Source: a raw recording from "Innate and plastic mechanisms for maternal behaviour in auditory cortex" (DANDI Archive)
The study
Mouse pups away from the nest emit ultrasonic distress calls, and virgin females co-housed with a mother and litter can come to retrieve them. The authors image calcium in excitatory or inhibitory neurons of the auditory cortex of female mice while playing pure tones, pup calls, and calls morphed to be faster or slower, to ask how much of the cortical sensitivity to calls is innate and how experience and oxytocin shape it.

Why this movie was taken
It is one of many recordings, made to compare responses across sounds and co-housing stages; it was not picked for what it shows. A C57BL/6 virgin female was imaged in vivo 24 h after she first retrieved pups, while pup calls with altered intervals between syllables were played (the session name suggests versions of call '71b', listed as a prototype). Sound times are not stored. One grey panel: two-photon imaging of a calcium indicator (not named) in excitatory neurons; brighter means more calcium, which rises with firing. Excerpt of raw frames 1312-1545 of 2020, 3.9 frames per s, 0 to 59.14 s on the clip's clock. Running mean of 3 frames (0.8 s), slight smoothing, fixed contrast, no motion or bleaching correction. Scale not recorded; the view may be rotated or mirrored.

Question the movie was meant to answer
Do excitatory neurons in this field change in brightness while morphed calls are played, and if so which ones, when, and how strongly?

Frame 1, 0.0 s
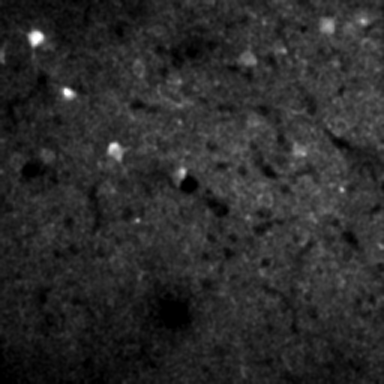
This is a living sheet of auditory cortex, where excitatory, presumably pyramidal, neurons receive sound-driven input from the thalamus and from neighbouring cortex. When such a cell fires, voltage-gated channels admit calcium, the indicator brightens within a fraction of a second, and the signal then decays over roughly a second or more as calcium is pumped out. In other work, usually only a minority of these cells respond to any one sound, held sparse by local inhibition and often unreliable from trial to trial. Changing the gaps between syllables tests whether cells are tuned to the natural rhythm of pup calls, here a day after this female first retrieved pups.

At this moment most neurons appear to be at low calcium: several somata are faint rings, with indicator in the cytoplasm and little in the nucleus, set in a dim mesh of dendrites and axons. Dark round and elongated gaps are probably blood vessels, with some unlabelled cell bodies. A few somata are bright and filled, one with a short process and one against a vessel. They may be firing, but steady brightness could equally mean heavy indicator expression or poor health; only changes over time will separate these.

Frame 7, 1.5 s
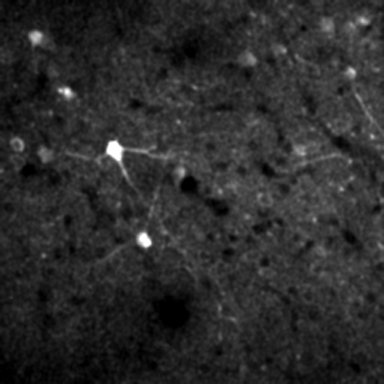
Several neurons enter a shared burst of activity, and the tissue holds still enough that firing explains most of it. The field stays quiet until about 0.8 s. From 1.0 to 1.5 s the central-left neuron, already moderately bright, brightens strongly along with dendrites on several sides. A neuron below it goes from undetectable to a ring to a filled soma with thin processes. Another soma and its long process light up near the upper right, as does a ring-shaped soma near the left edge. Back-propagating spikes would carry calcium into the dendrites this way, and the shared onset would fit a common input, such as a call or a change in arousal. The frame averaging spreads even an abrupt onset over about 0.8 s.

Blood vessels do not change with firing, so in other work they are used to track depth [PMC7318612]. Here the vessel outlines and several static ring-shaped somata keep their form through the burst. One lower-left ring blurs and a small bright spot vanishes, so a small local shift may add to the picture. The top-left cell has dimmed smoothly since the clip began, as calcium clearance after earlier firing would produce.

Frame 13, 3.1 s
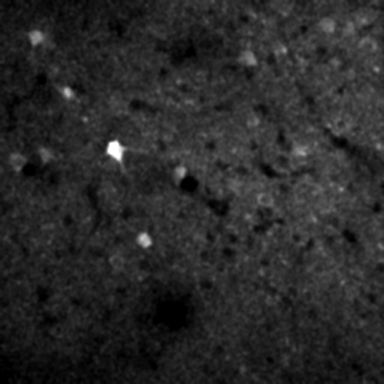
The burst is subsiding, and the order of fading fits calcium clearance after firing. The central-left neuron loses its fine distal dendrites first, then its thicker proximal ones, while its soma stays too bright to read any decline. The neuron below it loses its thin processes by about 2.3 s, and its soma dims in place from about 2.6 s. Thin dendrites have much membrane for their volume, so pumps and exchangers can clear them sooner than a soma.

The upper-right soma with the long process also fades away, smoothly and with a time constant of about 0.9 s, so clearance explains its loss well. At the left edge, the ring-shaped soma fades from about 2 s as a different one beside a vessel brightens to a peak near 2.8 s, and another ring emerges at the upper right. With the vessels holding their form, these are probably cells firing in turn, although slight movement in depth could add to the exchange. The events cannot be tied to a call, and saturation hides the true peak of the two central somata.

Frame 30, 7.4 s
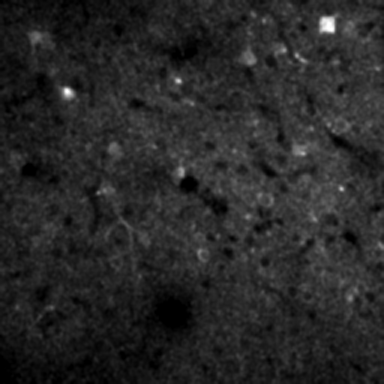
Several structures rise again together at about 4 to 4.6 s, after which neurons follow separate courses. The lower neuron falls to about a third of its peak by 3.8 s, rebounds almost to that peak at 4.6 s, then fades. Two small spots at the right, a spot in the upper-right corner and the small upper-left soma brighten in the same second, and the left-edge somata recover slightly. The central-left neuron does not rise again, and vessel outlines stay steady, so a second volley of spikes explains the rebound better than refocusing.

The central-left neuron stays near saturation until about 4.6 s, then dims in place to a faint soma by 7.4 s. A decline this gradual is what calcium clearance predicts, and strengthens the case that its earlier rise was firing.

A squarish upper-right soma nearer the corner, distinct from the one with the long process, begins to brighten by 5.1 s, saturates at 5.9 s and starts dimming at 7.4 s. Its immediate neighbours hardly change, making it the best candidate here for a burst of spikes. I will call it the upper-right neuron. A branched dendrite glows faintly from 6.9 to 7.4 s, from brief dendritic calcium or a small shift. None of this can be assigned to a call.

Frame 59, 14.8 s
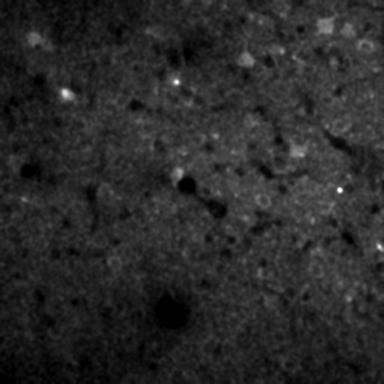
The right-hand neighbour of the upper-right neuron now fires a strong burst, while the earlier bursts clear. Its soma is faint until 7.4 s, brightens more than threefold by 8.2 s and fades in place over the next few seconds, with a time constant of about 1.8 s. The upper-right soma is dimming throughout, still bright at 8.7 s, clearly dimmer by 10.0 s and faint by 12.3 to 13.6 s, so the two cells are probably driven separately. Its partial recovery at 14.8 s coincides with a new ring-shaped soma nearby, so a depth shift could contribute there.

The central-left neuron fades into the background. The branched dendrite is gone by about 7.9 s, whereas a ring-shaped soma below centre lingers and fades gradually until about 9.5 s, as separate calcium signals would.

Two small spots at the right brighten together again at about 12.3 s, peak near 13.1 s and then decline. Their matched time courses in both episodes suggest branches of one neuron crossing the plane, filled with calcium by spikes. The upper-left soma never becomes dim, but it rises sharply near 8 and 12 s with slower falls between, which favours repeated firing on a bright baseline.

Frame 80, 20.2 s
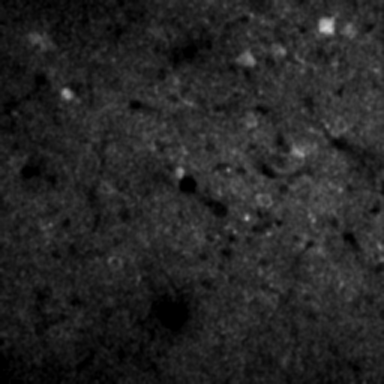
Neurons and neurites rise and fall on separate schedules, so activity here looks sparse and staggered. Three small spots beside the central vessels brighten together from 15.0 s to a peak near 15.7 s, dip, peak again near 17.7 s and fade almost away by 20.2 s. That closely matched double rise, with steady vessel outlines, suggests branches of one neuron crossing the plane, filled with calcium by two bouts of spikes.

A compact soma or thick process above the vessels flashes from background to very bright between 17.0 and 17.7 s, then decays in place with a time constant of about 1 s, as a brief burst of spikes would. Another soma to its upper left rises and decays alongside it. The upper-right soma is weak until 16.6 s, rises in two steps to saturation by 18.7 s while its neighbours barely change, and is already dimming again by 20.2 s, its second strong rise and good evidence of firing.

The upper-left soma brightens by 15.9 s and is clearly dimmer by 20.2 s, another sign that its brightness is not fixed. A nearby ring-shaped soma in the upper right also fades over the last 3 s, too gradually for an abrupt focal shift.

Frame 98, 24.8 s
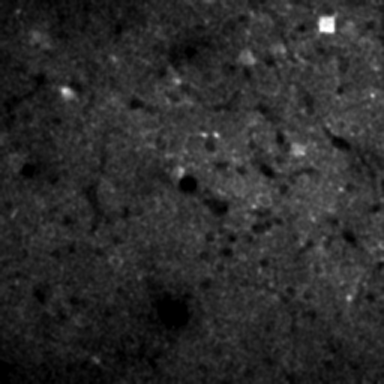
The upper-right neuron completes another calcium cycle and starts a new one, the best evidence so far that it fires in repeated bouts. Its soma dims in place from 20.2 to 22.5 s, stays low at 23.3 s, then jumps by 24.1 s and saturates by 24.8 s. A fast rise after a slower fall is what spike-driven calcium entry and clearance predict, and its right-hand neighbour does not rise with it. This third strong rise follows the second sooner than the second followed the first, but without sound times that spacing cannot be linked to calls.

The upper-left soma fades until 24.1 s and brightens abruptly at 24.8 s, when paired spots above the central vessels and scattered spots elsewhere also appear. These are probably active dendrites or axons, yet ring-shaped somata beside the right-hand vessel fade at the same time, so a depth shift may contribute. The triangular upper soma changes little, which favours steady baseline fluorescence there.

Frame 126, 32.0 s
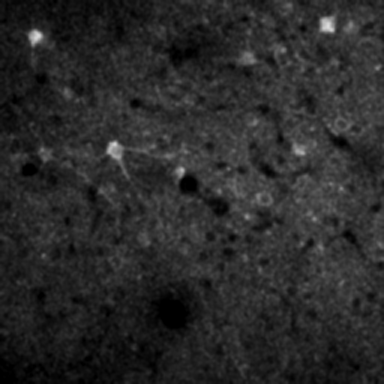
The central-left neuron lights up for a second time, and it is probably firing again. It is undetectable at 30.7 s, yet by 32.0 s its soma and several dendrites are bright together, as expected if back-propagating spikes open calcium channels along the branches. The nearby upper-left and top-left somata hardly change over that step. A soma and thin neurites also emerge beside the left-hand vessel, and the neuron below the central-left cell brightens slightly. All three rose together in the first burst, and vessels and static somata keep their form, so shared input is more likely than tissue movement.

The upper-right neuron stays saturated through about 30 s, then dims slowly in place. This longer plateau suggests continued spiking before clearance takes over, although saturation hides the true peak.

A ring-shaped soma beside the left-hand vessel flashes briefly near 26 s. The top-left cell and its process brighten by 27.1 s, dip, and brighten again at 30.7 s, while the upper-left soma declines steadily from 26.1 s. Those mismatched time courses favour independent activity over a single focal shift.

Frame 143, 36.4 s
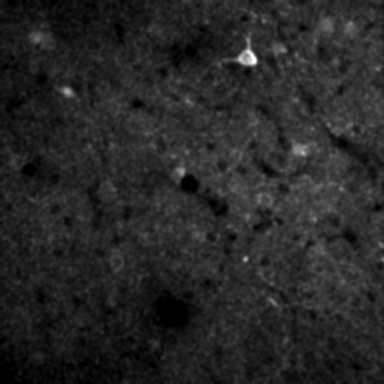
The triangular upper neuron abruptly joins the active cells, probably with a burst of spikes. Its soma holds a steady, moderate brightness through 35.6 s, then by 36.4 s its cytoplasm and two dendrites are bright around a dimmer nucleus. Calcium entry through the soma and proximal branches at once is what back-propagating spikes would produce, and the soma just to its right barely changes. This corrects my earlier reading: its baseline was steady, but the cell can respond.

The central-left neuron loses its dendrites by 32.8 s and most of its somatic signal by 33.5 s, much faster than after its first event. That suggests a briefer burst, with movement out of focus possibly hastening the loss. The upper-right and top-left somata dim gradually in place, consistent with clearance, while the small upper-left soma brightens from 34.3 s, so activity remains staggered.

The ring-shaped soma beside the right-hand vessel is lost by 36.4 s, so a depth shift may contribute to the new spots and short neurite at lower right.

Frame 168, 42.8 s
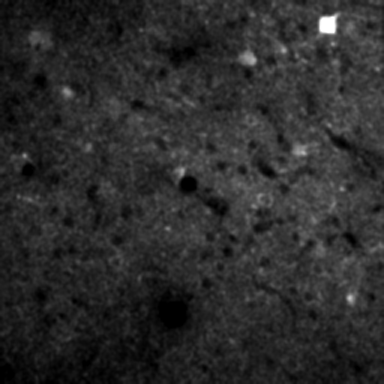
The upper-right neuron fires again, probably in two steps, while the triangular neuron clears its calcium slowly. The triangular cell's soma peaks near 36.6 s and loses its dendritic signal by 37.4 s. It drops quickly at first, but at 38.4 s it still holds roughly two fifths of its rise, and a weaker excess remains at 42.8 s. Dendrites clearing before the soma is the expected order, and the long somatic tail suggests either slow clearance or a few trailing spikes.

The upper-right soma is faint until 38.4 s, rises modestly to a small peak at 39.4 s, slips back by 40.7 s, then climbs from about 41.2 s to saturation by 42.2 s, with a short process at 42.8 s. A few spikes followed by a stronger burst would explain this, and its right-hand neighbour does not follow. The nearby triangular soma continues its slow decline without a matching jump, making a focal shift an unlikely cause.

A soma at the right edge at 39.4 s and a ring-shaped soma in the upper left at 40.7 s each fade by the next view, so brief firing and brief movement cannot be separated. A small lower-right structure, perhaps a dendrite, stays bright from 41.7 s.

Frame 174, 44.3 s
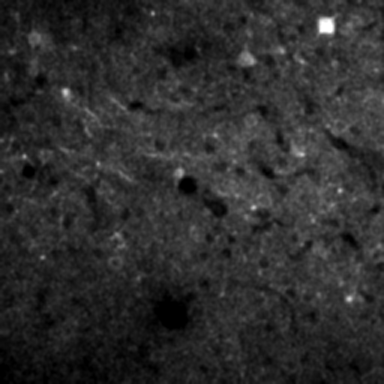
Fine neurites across the left half of the field light up together, the start of a broad rise in activity. They first show faintly at 43.8 s and are distinct by 44.3 s as several thin segments and a bright dot. Some overlie the paths where the central-left neuron's dendrites lit up in its earlier events, while others run close to the upper-left soma and toward the soma beside the left-hand vessel. The somata are only beginning to follow: the upper-left soma and the one beside the vessel rise by 44.3 s, and the central-left soma is still near background. Calcium may be entering dendrites through synaptic input or local spikes before the cell bodies, or the segments may belong to axons or to cells outside this plane.

Vessels keep their form and the field drifts only slightly, and the background mesh on the left brightens as well, so a depth shift is unlikely to be the main cause, though a small one cannot be excluded. A ring-shaped soma near the lower left also appears from 44.0 s.

The upper-right soma stays saturated but loses its short process, as early clearance would produce, while the triangular soma is still sinking slowly toward its resting level.

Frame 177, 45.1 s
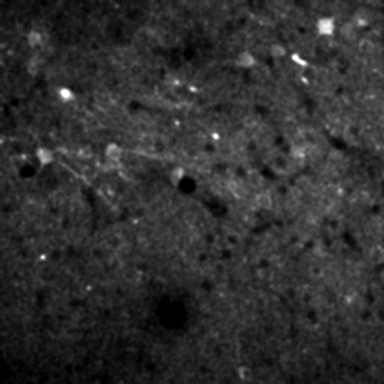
Activity across the left half of the field surges, the most widespread joint brightening so far. The soma beside the left-hand vessel brightens with a fine process, the central-left soma lights up as a ring with dendrites, and the upper-left soma climbs to saturation. Long neurites connect through the same region, and even the background mesh there, made of unresolved dendrites and axons, rises by about a tenth, while in the upper right it hardly changes. A shared input or a change in arousal could recruit so many processes at once.

A short rod in the upper right, probably a dendrite, becomes very bright, and spots above the central vessels return. The vessel outlines and most static ring-shaped somata hold their shape, so this is probably firing with only minor movement. The central-left soma and the one beside the left-hand vessel also brightened together at 32.0 s, so they may share an input. The ring that appeared at the lower left fades again as quickly as a brief calcium transient would.

The upper-right soma begins to dim, consistent with clearance, so it is not part of this surge.

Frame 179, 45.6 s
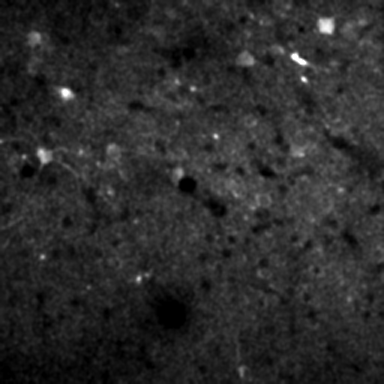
The surge is fading, and the parts fade in the order that calcium clearance predicts. The left-hand neurites dim first and most by 45.6 s, including those beside the central-left soma, which itself dims only modestly. The background mesh falls back too. The soma beside the left-hand vessel is still slightly brighter than at 45.1 s and keeps a curved process, so it may be spiking a little longer than its neighbours. Vessels and static somata keep their outlines over this half second, which makes refocusing a weaker explanation for the loss of so many processes.

The short rod and the spot next to it, probably one dendrite, are still brightening as the spots above the central vessels fade, so calcium probably remains high in that branch. The upper-right and upper-left somata also remain bright, and the triangular soma barely changes. A small paired spot emerges above the large lower vessel, brightening quickly in a field that is nearly still, so calcium entering a neurite is a reasonable guess.

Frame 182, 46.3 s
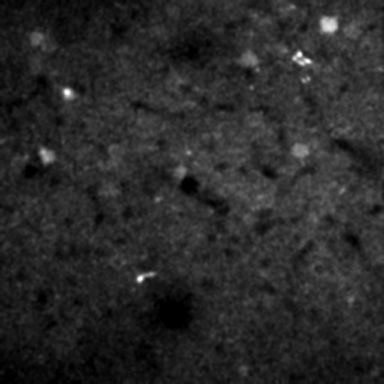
The tissue now moves abruptly, beginning at about 46 s, so the last traces of the surge fade in a shifting picture. Vessel profiles and somata slide sideways together, and several dark profiles change form, which points to some movement in depth as well. The curved process and other left-hand neurites, already dimming before the move, are gone by 46.3 s, so both clearance and defocus may have removed them. The ring-shaped somata near the central vessels fade. The soma beside the right-hand vessel turns from an uneven patch into an evenly filled disc with only a modest gain in brightness, probably because the plane now cuts it at a different level.

The bright rod and its neighbouring spot break into clusters together, most likely because the averaging overlays displaced positions of the same dendrite, whose calcium probably remains high. The short segment above the large lower vessel brightens to a peak near 46.1 s. It was already rising before the move, so calcium entering a neurite is a likely cause.

The upper-right and upper-left somata are still bright, though both are slipping from their earlier levels.

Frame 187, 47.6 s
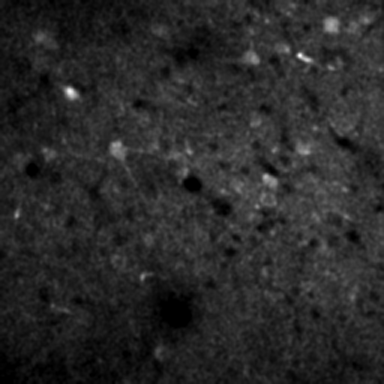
The tissue keeps shifting in the same direction and comes to rest displaced by 47.6 s, while the central-left neuron begins to brighten again. That neuron re-emerges from 47.1 s and by 47.6 s shows a moderately bright soma with thin dendrites on several sides. The rise could be the start of spiking or its return to focus, because it overlaps the end of the movement. The soma beside the left-hand vessel fades over the same interval. A filled soma appears against a small vessel right of centre by 46.9 s and is brightest near 47.4 s, followed by a ring-shaped soma just below it; refocusing or a brief burst would both fit. The soma beside the right-hand vessel turns from an even disc into a partial cup, which is a change of plane.

The short segment above the large lower vessel shrinks to a dim hook, consistent with clearance, refocusing or both. The bright rod re-forms as one piece, supporting the view that its splitting came from averaged displacements.

The upper-right soma brightens slightly at 46.9 s, then dims in place, probably by clearance with some focal loss. The upper-left soma dips at 46.9 s and recovers elongated, so its rebound is ambiguous.

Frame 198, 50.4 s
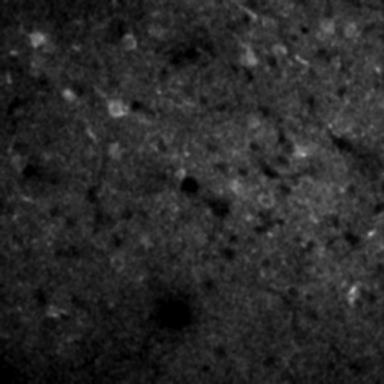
The central-left neuron fires again, making its faint rise at 47.6 s more likely the start of a burst than I allowed. Its soma and dendrites brighten by 48.1 s and the soma peaks near 48.4 s. The dendrites are largely gone by 49.2 s, while the soma fades in place until it is faint at 50.4 s. Dendrites clearing before the soma is the order expected of calcium removal. The neuron below it appears by 48.1 s, peaks near 48.6 s and fades alongside, repeating the pairing of the first burst, and the soma beside the left-hand vessel recovers briefly with them. The field stays put sideways through these peaks, so shared input is the better explanation. The right-of-centre soma fades smoothly during this time, as its own calcium clearance would produce.

The upper-left and upper-right somata and the bright rod dim largely in place, consistent with clearance. A lower-right neurite strengthens from 48.6 s, possibly through dendritic calcium entry. From about 49.3 to 50 s the field slides part of the way back. Just afterwards, a ring-shaped soma with a process appears above the central-left neuron as the top-left cell brightens; new spiking or a change of depth would fit.

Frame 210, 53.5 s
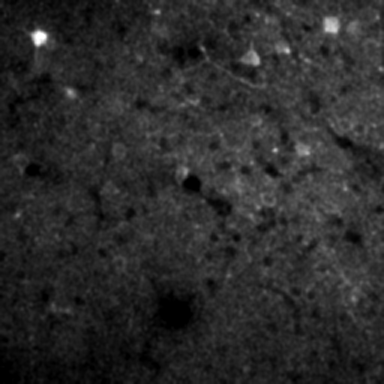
The top-left and triangular neurons probably fire bursts, and the upper-right neuron fires more weakly than before. The top-left soma brightens sharply from 50.4 to 51.2 s, dips, then climbs further by 52.2 s and holds to 53.5 s, with a descending process that fades by the end. Sustained spiking or slow clearance would hold calcium high. The upper-right soma starts to rise with it but climbs in steps, staying below saturation and reaching its height near 53.0 s before slipping back. Its right-hand neighbour again does not follow.

The triangular neuron holds its baseline until 51.5 s, then its soma, upper dendrite and a fainter side dendrite brighten together, peaking near 52.2 s. The side dendrite fades first, and the soma has lost most of its gain by 53.5 s. This event is smaller and shorter than its earlier one.

The field slides sideways again between 51.5 and 52.2 s, so movement may add to the triangular neuron's onset. The ring-shaped soma above the central-left neuron peaks at 50.7 s and loses more than half its signal before that slide, then keeps fading, as clearance after a burst would. The lower-right neurites sharpen at 52.0 s, then are lost. The long thin neurite below the triangular cell appears only at 53.5 s, so it could be an active axon or dendrite, or newly focused.

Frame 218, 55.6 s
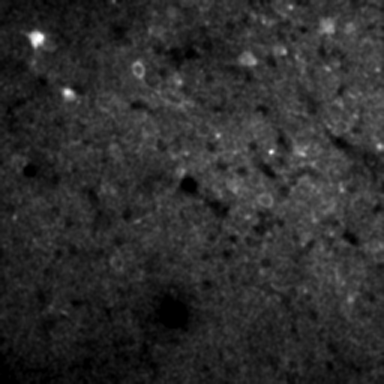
The burst in the upper-right neuron is winding down, while a tissue shift changes which structures are in view. The upper-right soma fades in place from 54.0 s and is only moderately bright by 55.6 s, as calcium clearance predicts. The triangular soma is almost back to its resting brightness and loses its upper dendrite by 55.6 s, though that last loss could be focal.

The long thin neurite below it breaks up by 54.3 s and is almost gone by 54.5 s, just before the field slides back sideways between about 54.5 and 55.3 s. A thin process can clear calcium that quickly, but leaving focus fits as well.

From 55.3 s a sharp ring-shaped soma appears in the upper left and faint neurites emerge below it. The ring's dark nucleus fits cytoplasmic indicator, and its arrival as the slide ends fits refocusing, although a burst of spikes remains possible. The upper-left soma more than doubles in brightness and the top-left soma rebounds strongly between 55.3 and 55.6 s, once the sideways movement is nearly over, so renewed firing there is likely but not proven. The brightening spots above the central vessels are similarly ambiguous.

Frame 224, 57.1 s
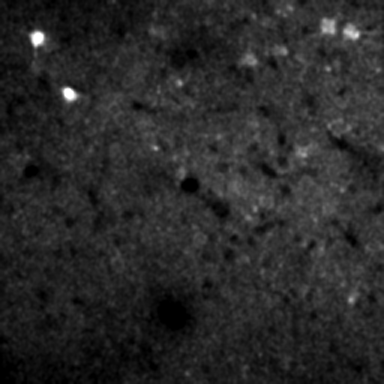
The right-hand neighbour of the upper-right neuron fires its second strong burst of this clip, the first having come near 8 s. Its soma is faint until 56.1 s, rises sharply at 56.3 s and peaks near 56.8 s, with thin processes reaching outward. By 57.1 s the oblique process has faded and the soma has dimmed slightly, as expected if back-propagating spikes loaded the dendrites and thin branches cleared first. The upper-right soma recovers modestly at about the same time, so shared input is possible, while the nearby triangular soma dims slightly rather than joining.

The top-left and upper-left somata also reach saturation, at about 55.8 and 56.1 s, and hold while smaller structures come and go, so both are probably firing. The field is now steadier than during the slide before 55.3 s. The ring-shaped soma in the upper left peaks at 55.8 s and then fades smoothly, which fits calcium clearance as well as a drift out of focus. The ring below the central vessels and the spots above those vessels fade too. Neurites beside the upper-left soma sharpen by 56.3 to 56.6 s and vanish, as dendrites of that firing cell would, though refocusing could also explain them.

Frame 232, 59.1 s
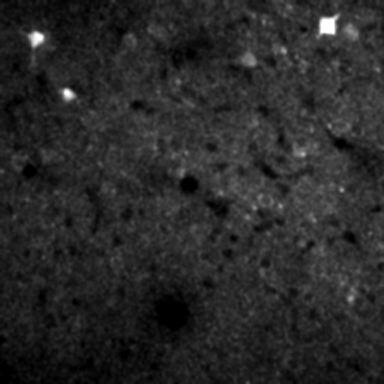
The upper-right neuron fires strongly again as its right-hand neighbour clears calcium, so the two are probably driven separately, which weakens the shared input I suggested at 57.1 s. The upper-right soma climbs from about 57.3 s to saturation by 58.9 s, with short processes at its corners by the end, while the neighbour dims in place to a faint disc. Opposite changes in adjacent cells are hard to explain by one focal shift.

The top-left soma dims until 58.9 s, then brightens at 59.1 s as its descending process returns; that could be renewed spiking or refocusing. The upper-left soma declines, consistent with clearance. A faint soma beside the left-hand vessel and spots by the central vessels come and go, so brief firing or slight movement continues.

Over the clip, the upper-right neuron gives the clearest evidence of activity, with five rises to saturation and one weaker one. Whether calls drive it cannot be judged without sound times.

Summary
Excitatory neurons of auditory cortex receive thalamic and cortical input. When they spike, calcium enters through voltage-gated channels, the indicator brightens, and pumps then clear the calcium over seconds. Here activity is mostly sparse and staggered, broken by a few joint events. The upper-right neuron cycles repeatedly, saturating from about 5.9, 18.7, 24.8, 42.2 and 58.9 s, with a weaker peak near 53.0 s. Its right-hand neighbour fires strongly twice, peaking near 8.2 and 56.8 s. The triangular neuron holds a steady baseline, broken by bursts peaking near 36.6 s, with a tail of several seconds, and 52.2 s. The central-left neuron, the one below it and a soma beside the left-hand vessel brighten together at 1.0 to 2.0, 32.0 and 48.4 s, though with different strengths, while vessels hold their form, so they probably share input. The widest joint event, at 43.8 to 45.6 s, lights somata, neurites and background mesh in the left half. The top-left and upper-left somata also rise and fall in their own bouts. The clearest tissue movement comes afterwards, abruptly at about 46 to 47.5 s, with smaller slides near 50, 52 and 55 s.

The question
The movie answers this partly. Some excitatory neurons do change brightness, most convincingly the upper-right one, and also its neighbour (8.2, 56.8 s), the triangular neuron (36.6 s, and less surely 52.2 s, when the tissue moves) and the central-left group (1.0 to 2.0, 32.0, 48.4 s). A compact soma above the central vessels fires once, at 17.7 s. The top-left and upper-left cells are also probably active. Changes that begin during the slides, such as those at 46 to 47.5 s, are less certain. Most of the field shows no clear somatic transient. Strength cannot be measured fully, because bright somata saturate, frames are averaged and motion is uncorrected. Without sound times, none of these events can be called a response to a morphed call, and no tuning to syllable interval can be judged.

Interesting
1. Adjacent neurons are active separately. The neighbour's burst at 8.2 s comes as the upper-right neuron dims, and at 59.1 s the roles are reversed. They may receive different inputs or inhibition; in other work, neighbouring auditory cortical neurons can respond very differently to natural sounds [PMC5830453]. I am fairly sure of the mismatch, not its cause. Motion-corrected imaging at several depths, aligned to repeated calls, would test it.

2. The upper-right neuron's bursts recur at irregular intervals of roughly 6 to 17 s, some with plateaus. In another recording of this field at the same stage it also saturates several times. In trained mice, a few percent of auditory cortical neurons fire bursts to a learned sound [PMC7459331], but sound drive, arousal and intrinsic bursting are all possible here. I am fairly sure of the repeats, but the cause is a guess. Silent trials with pupil and running measurements would help, and cell-attached recording would show whether plateaus are continued spiking.

3. In the joint event near 44 s, neurites brighten about half a second before the central-left soma, and a short rod, probably a dendrite, brightens from 44.3 s, peaks near 45.8 s and is almost back to baseline by 50 s. The rod also rose weakly near 4 and 6 s, so it is active rather than merely heavily labelled. Dendritic input ahead of somatic spikes, or active cells outside the plane, could explain this. My confidence is moderate for the event and low for the order, given frame averaging. Fast volumetric imaging with a calcium-independent structural marker would separate these.

